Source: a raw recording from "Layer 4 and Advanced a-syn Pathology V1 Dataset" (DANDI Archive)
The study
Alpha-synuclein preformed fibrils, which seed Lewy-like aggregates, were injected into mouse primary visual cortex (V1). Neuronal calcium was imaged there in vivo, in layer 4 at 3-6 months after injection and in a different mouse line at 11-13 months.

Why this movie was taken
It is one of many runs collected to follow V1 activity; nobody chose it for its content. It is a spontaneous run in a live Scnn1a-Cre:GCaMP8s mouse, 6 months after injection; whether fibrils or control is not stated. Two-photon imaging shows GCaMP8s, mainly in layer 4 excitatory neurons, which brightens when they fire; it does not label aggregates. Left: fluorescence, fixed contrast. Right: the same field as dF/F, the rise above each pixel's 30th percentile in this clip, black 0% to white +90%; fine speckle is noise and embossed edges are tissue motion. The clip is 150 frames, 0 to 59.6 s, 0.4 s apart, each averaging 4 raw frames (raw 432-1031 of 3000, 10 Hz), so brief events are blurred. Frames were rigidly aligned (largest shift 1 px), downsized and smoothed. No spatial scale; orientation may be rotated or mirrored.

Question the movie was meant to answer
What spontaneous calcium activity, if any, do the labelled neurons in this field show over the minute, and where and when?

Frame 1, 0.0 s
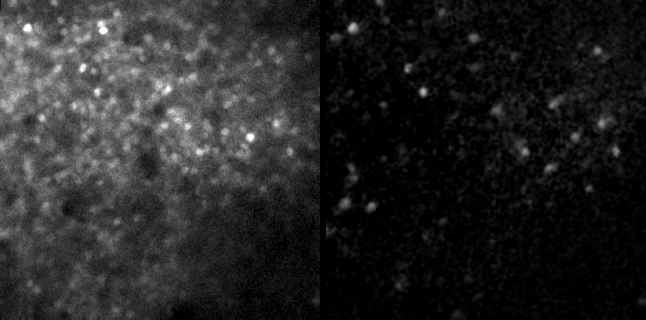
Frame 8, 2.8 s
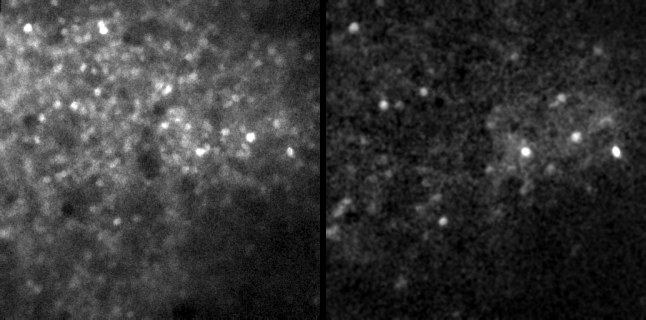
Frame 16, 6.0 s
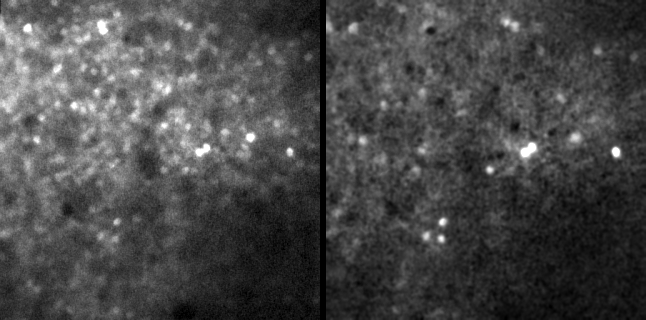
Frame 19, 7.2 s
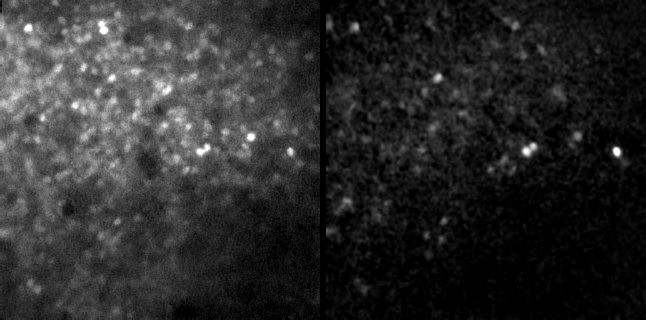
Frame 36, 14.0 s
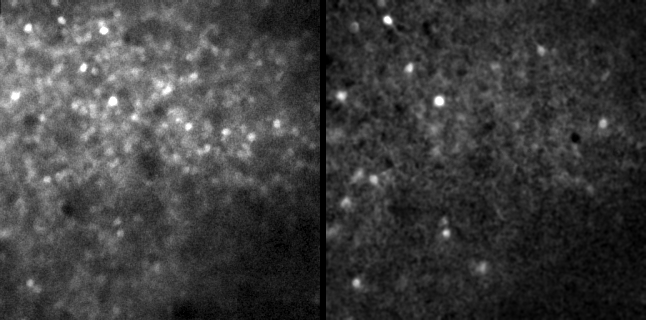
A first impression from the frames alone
Two sets of neurons seem to take turns, and members of the resting set appear as dark holes when the other is active. Frames: set A is active at about 2-8, 25-44 and 58.4 s; set B dominates at about 10-16 and 45-54 s. Several dark soma-sized spots in the A epochs lie where B neurons later shine. The first upper-tissue site is dark at 6.0, 26.8-27.2 and 31.6 s, the second at 2.8-3.2 s, and the central-patch site at 6.0, 37.2, 40.8 and 42.4 s. Conversely, the A neuron that is bright at rest is dark at 14.0 s. The notes treated these spots only as somata bright at rest that were not recruited. Inference: the sets may compete through shared inhibition or switch with brain state. A slow change in imaging depth that swaps which cells are in focus, or division of a haze rise by a bright baseline, could mimic this. Exclusivity is imperfect: the first upper-tissue cell is raised at 0.0 s, and the neuron bright at rest is itself dark at 26.8-27.2 s while the far-flank cell is strong.

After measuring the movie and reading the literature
Brain cells seem to alternate; dark holes mislead
In a one-minute recording of mouse visual cortex, a few cells stay bright for ten seconds or so while certain others are quiet, but this alternation is not clearly stronger than chance for such slow signals, and the dark holes are best explained as resting cells in front of a brightening haze.

What cannot be tested comes first: behaviour, stimulus, injection and depth are not recorded, I had 600 of 3000 raw frames, and these cells could not be found in the second run of this mouse. The test the competition idea most needs, exclusion beyond chance, came out short of significance.

The bouts themselves are seen. With the surround removed, the far-flank cell is on at about 2-8, 26-36 and 41-44 s, and the larger upper-tissue cell at 10-19 and 44-54 s. All 6 of 6 cross-set pairs are negative, but only 2 of 6 pass an uncorrected shift test. The bright-at-rest cell stays on to 47 s beside active upper cells.

The two group traces correlate at -0.69; 10 of 150 shifts are as low, about p 0.07, for five cells picked because they looked opposed. Searching independently shifted traces for the best such group gives about -0.82. Strongly negative pairs are no commoner than chance among 60 cells. Against this, pairs strongly negative in the first half stay negative in the second (-0.34), and first-half structure predicts the second (r 0.63). So loose co-active groups recur in this one movie. Whether anything switches between them is open. Spontaneous ensembles and opposite locomotion coupling are already known in V1.

The holes are best read as a display effect. In 34 inactive bright spots, soma light rises about one for one with the surround (slope 1.15), and the three upper and patch cells do the same when low (0.95-1.07). The same added light is a smaller percentage of a bright soma, and the 30th-percentile baseline sits above the floor of an often-active cell. A bright landmark with almost no transients becomes a hole too. Holes follow haze in 6 of 6 movies (rho 0.66-0.83). Going the other way, one cell of three (B1) is 6% lower, after surround correction, in the other set's epochs, and B3 rose only 1 unit at 42.4 s while its surround rose 56.

Processing matters. The baseline creates or deepens the holes, and a one-minute excerpt of slow signals can create negative correlations. Averaging four frames blurs fast events but would not produce ten-second bouts. Clipping affects the bright-at-rest cell in 57% of frames, though the other panel agrees.

A focal shift is unlikely: 21 of 231 bright spots change over 15%, 11 up and 10 down, although quiet tissue is slightly more alike within than between states. Mechanism is untested.

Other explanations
Brain state, or unrecorded visual input, favouring different cells: fits the split-half repeat and the negative pairs that stay negative. Needs pupil, running or stimulus records, which do not exist here. About 22%.

Competition through shared inhibition: needs suppression below rest and time-locked exclusion. Low-state slopes show no suppression in 3 of 3 B cells; corrected level is lower in A epochs in 1 of 3; exclusion shift p about 0.07. Inhibitory cells are not labelled. About 5%.

Slow focal change: 63% of 231 bright spots change <5% between A and B epochs; 21 change >15%, 11 up and 10 down; rises are faster than falls (skew 0.8-1.4); no lateral shift between epochs (<0.03 px). Against my reading: even quiet-pixel images are a little more alike within than between states (0.982 and 0.984 v 0.972-0.980). No z-stack, so a small axial effect is not excluded. About 3% as main cause.

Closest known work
Nearest, PMC8376248 (opened, passages): spontaneous V1 L2/3 ensembles lasting weeks, and cells correlated positively or negatively with locomotion. Same: spontaneous co-active groups in V1. Differs: layer 2/3, behaviour recorded, many sessions. Left as new here: only the layer and mouse line, over one minute.

PMC11015011 (opened, passages): V1 L2/3 onsemble/offsemble, one group coactive while another is specifically inactivated. Differs: grating-driven, many trials.

PMC6458908 (opened, passages): slow firing anticorrelated with the population and tied to arousal; cites opposite-sign arousal coupling in V1. Differs: prefrontal spiking.

PMC8643497 (opened, passages): fibril-injected mice, S1 L2/3, raised activity and synchrony. Alternation not described in the passages read.

PMC5823956 (not opened, abstract): out-of-focus and neuropil light contaminates soma traces. Same problem in general; dark holes not seen in the abstract.

PMC5030095 (not opened, abstract): locomotion effects in V1 L2/3 and L4.

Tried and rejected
Spatial clustering of co-active cells: mean correlation 0.07-0.18 in every distance bin, no trend. Set A as one recurring state: early and late A patterns correlate -0.01; the two B epochs correlate 0.49, but the strongest recurrence of any 5 s block (0.53) is under the surrogate 95% level (0.65). Matching cells to the second run of 1152: failed, local correlations 0.20-0.58 v null 0.17-0.37. The landmark (103,29) is saturated in the left panel, so it serves only as a right-panel hole control.

